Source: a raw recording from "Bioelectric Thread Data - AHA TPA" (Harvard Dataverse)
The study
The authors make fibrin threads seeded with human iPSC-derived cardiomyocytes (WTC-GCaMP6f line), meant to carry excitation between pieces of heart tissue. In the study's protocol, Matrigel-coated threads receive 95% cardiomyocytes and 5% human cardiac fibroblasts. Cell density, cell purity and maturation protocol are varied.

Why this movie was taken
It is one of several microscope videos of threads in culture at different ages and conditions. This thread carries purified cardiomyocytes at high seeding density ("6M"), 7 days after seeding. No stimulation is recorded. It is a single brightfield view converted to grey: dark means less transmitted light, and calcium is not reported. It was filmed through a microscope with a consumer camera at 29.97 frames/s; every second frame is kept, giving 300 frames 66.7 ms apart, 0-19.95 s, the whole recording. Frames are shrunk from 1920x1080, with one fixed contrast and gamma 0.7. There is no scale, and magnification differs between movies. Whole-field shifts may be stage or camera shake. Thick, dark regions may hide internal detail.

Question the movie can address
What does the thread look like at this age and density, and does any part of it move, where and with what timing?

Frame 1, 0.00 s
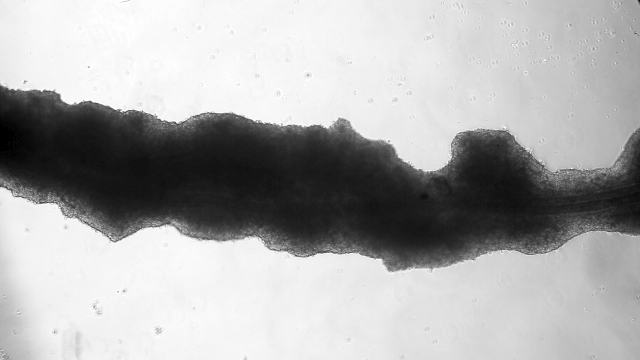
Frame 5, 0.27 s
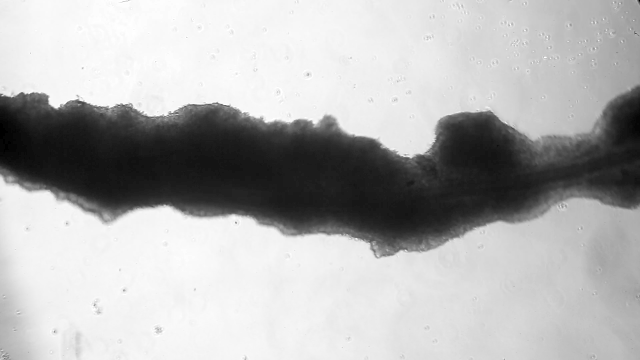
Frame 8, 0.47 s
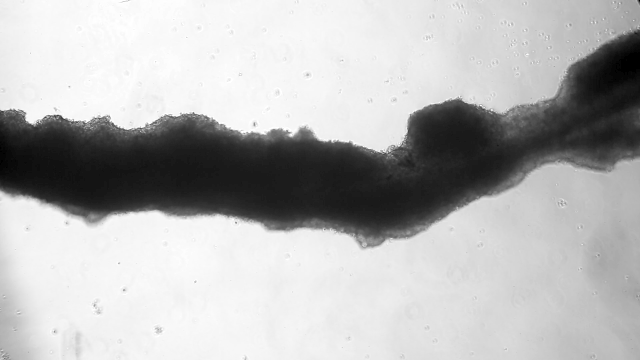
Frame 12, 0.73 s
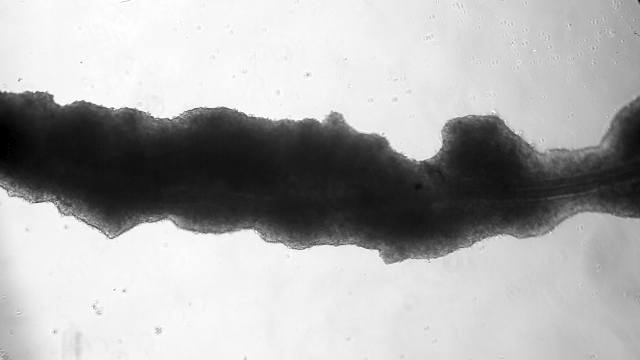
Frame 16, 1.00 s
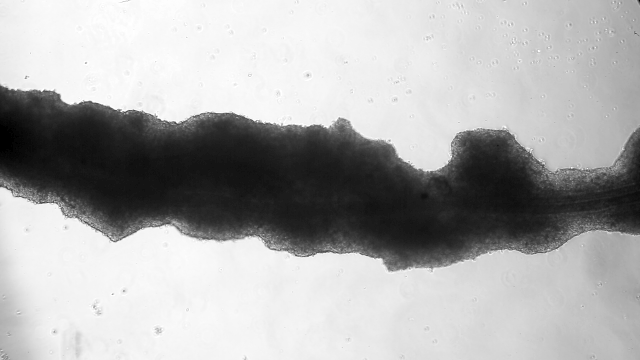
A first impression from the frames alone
The thread seems to bend and unbend by different paths: roll or tilt comes early in contraction and is undone before the bend is. Seen in frames: at 2.27 s (early contraction) and 1.67 s (recoil of the previous beat) the large lobe and neck are displaced by similar amounts, but the sleeve differs. In contraction it already looks narrow, its margin opposite the lobe is blurred, and extra small bumps show on its lobed side. In recoil it is broad, its margins are sharp, and a crisp core line runs under the lobe. The first beat (0.27 against 0.73 s) looks similar. Roll and bend therefore seem to trace a loop, not one reversible path. The notes report that the lobe lags in recoil and that the thread rolls, but not this difference at matched displacement. Inference: active force may twist or lift the thread first, with the elastic core then unbending it slowly; different relaxation times along the thread, drag and inertia are alternatives. A non-reciprocal stroke could also push fluid in one net direction.

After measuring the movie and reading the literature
Beating heart thread bends and recovers by different routes
With each of 20 beats of one lab-grown heart-muscle thread, its thick part looks about a quarter narrower as the thread bends, then regains half that width about 0.13 seconds before the side lobe swings back, so the outward and return shapes differ.

What cannot be said comes first. This is one view of one thread: roll was not measured, an attempt to track the interior failed, and nothing here measures force or flow.

What is seen is robust. At three quarters of the lobe's travel the sleeve is about 21 px wider in recoil than in contraction, in 20 of 20 beats, even with the least favourable neighbouring frames. At smaller lobe travel the gap has the same sign in 20 of 20 beats, but it depends on interpolating a fast contraction: the worst-case bracket keeps only 13 of 20 beats at half travel and 3 of 20 at a quarter. Against the neck it keeps at least 19 of 20. Loop direction is the same in 18 of 18 beats, and null pairs give almost none.

Projection cannot be excluded as the source of the narrowing itself: a rolling or lifted sleeve would look narrower without changing. Averaging did not make the loop, which is measured frame by frame. Shrinking, contrast and gamma are fixed and cannot depend on direction. Motion blur is ruled out, since margins are soft when almost still, and the background barely moves.

The first reader's order needs correcting. Narrowing and lobe bend reach half-change together, within about 10 ms. The sleeve then peaks two frames before the lobe and regains half its width 0.13 s before it.

The delay test cuts against the wider claim. One 47 ms lag, less than a frame, almost aligns width with the thread's lengthwise slide (4.8% mismatch against 2.9-3.9% in nulls) and mostly aligns it with the neck (9.8%). Only the lobe keeps a large mismatch (19.4%), and its slow recoil was already noted. So I read the loop as mainly a lag between linked parts plus a slow lobe.

Roll or tilt remains the better reading of the narrowing. The lower rim shrinks and the upper rim widens in 20 of 20 beats, though the upper by only 1 px, and bumps appear on the lobed side. One-sided narrowing is open.

Beats repeat every 1.0004 s with SD below 1 ms, suggesting unrecorded 1 Hz pacing. They are repeats of one preparation, not independent samples.

Elsewhere the width change is absent in 2 of 2 movies measured, with far less motion. Looped landmark paths occur in 4 of 4, with day 1 mixed and ramp-paced lacking a null, so looped paths look ordinary in this dataset.

The nearest opened work is torsional hysteresis in the left ventricle (PMC3559450). What remains new is only this loop in a loosely held fibrin thread; contracting fibrin microthreads are known (PMC6004416). Side-on or fast depth imaging would decide on roll.

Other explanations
1. Nearly constant lag between linked parts: now the favoured description for sleeve against slide; incomplete for the neck, clearly insufficient for the lobe.
2. The lobe's slow recoil, noted already by the first reader: contributes to the lobe loop. Not the sole cause; the loop persists against neck and slide in 20 of 20 beats.
3. True one-sided narrowing or curling: about 30%. Projected width falls 26%; not excluded.
4. Lift with defocus: both margins soften. Likely contributes; cannot alone move landmarks inward by 10-27 px.
5. Motion blur: rejected.
6. Stage shake: rejected. Rolling shutter: very unlikely, at most about one 33 ms video frame over the whole height (inference).
7. Interpolation of sparse contraction frames: can explain the lobe gap at 25% and possibly 50%, not at 75%.
8. Conduction delay along the thread: left and right sleeve halves differ by about 10 ms. Sampling is too coarse to exclude a role.

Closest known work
Nearest: PMC3559450 (opened): torsional hysteresis, the area within the torsion-volume loop of the human left ventricle. Same principle (a rotation measure and another shape measure follow different paths in systole and diastole); differs in being a whole heart with torsion measured directly.
PMC6004416 (passages opened): fibrin microthreads with pluripotent stem cell cardiomyocytes, scored for beat rate, strain and contraction angle. Same kind of construct; no outward-versus-return path in the passages read.
PMC11653608 (passages opened): crossed-layer iPSC cardiac tissues that twist by design; no return-path loop in the passages read.
PMC7511828 (passages opened): iPSC cardiomyocyte sheets whose contraction and relaxation motions differ by region and pacing site; flat sheets.
PMC9299844 (passages opened): rigid attachment makes contraction profiles complex; no geometry loop.
Left as new: only the measured width-bend loop in a loosely held fibrin thread.

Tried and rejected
Interior texture tracking to tell roll from squeeze: closure errors up to tens of pixels. Automatic speck detection jumped between features; not used. Contour-difference 'rim width' not used as sharpness; image gradient used instead. The earlier averaged delay test could hide beat differences, so it was repeated beat by beat. Single-beat loops in other movies were replaced by all sampled beats with quiet-window nulls where possible.

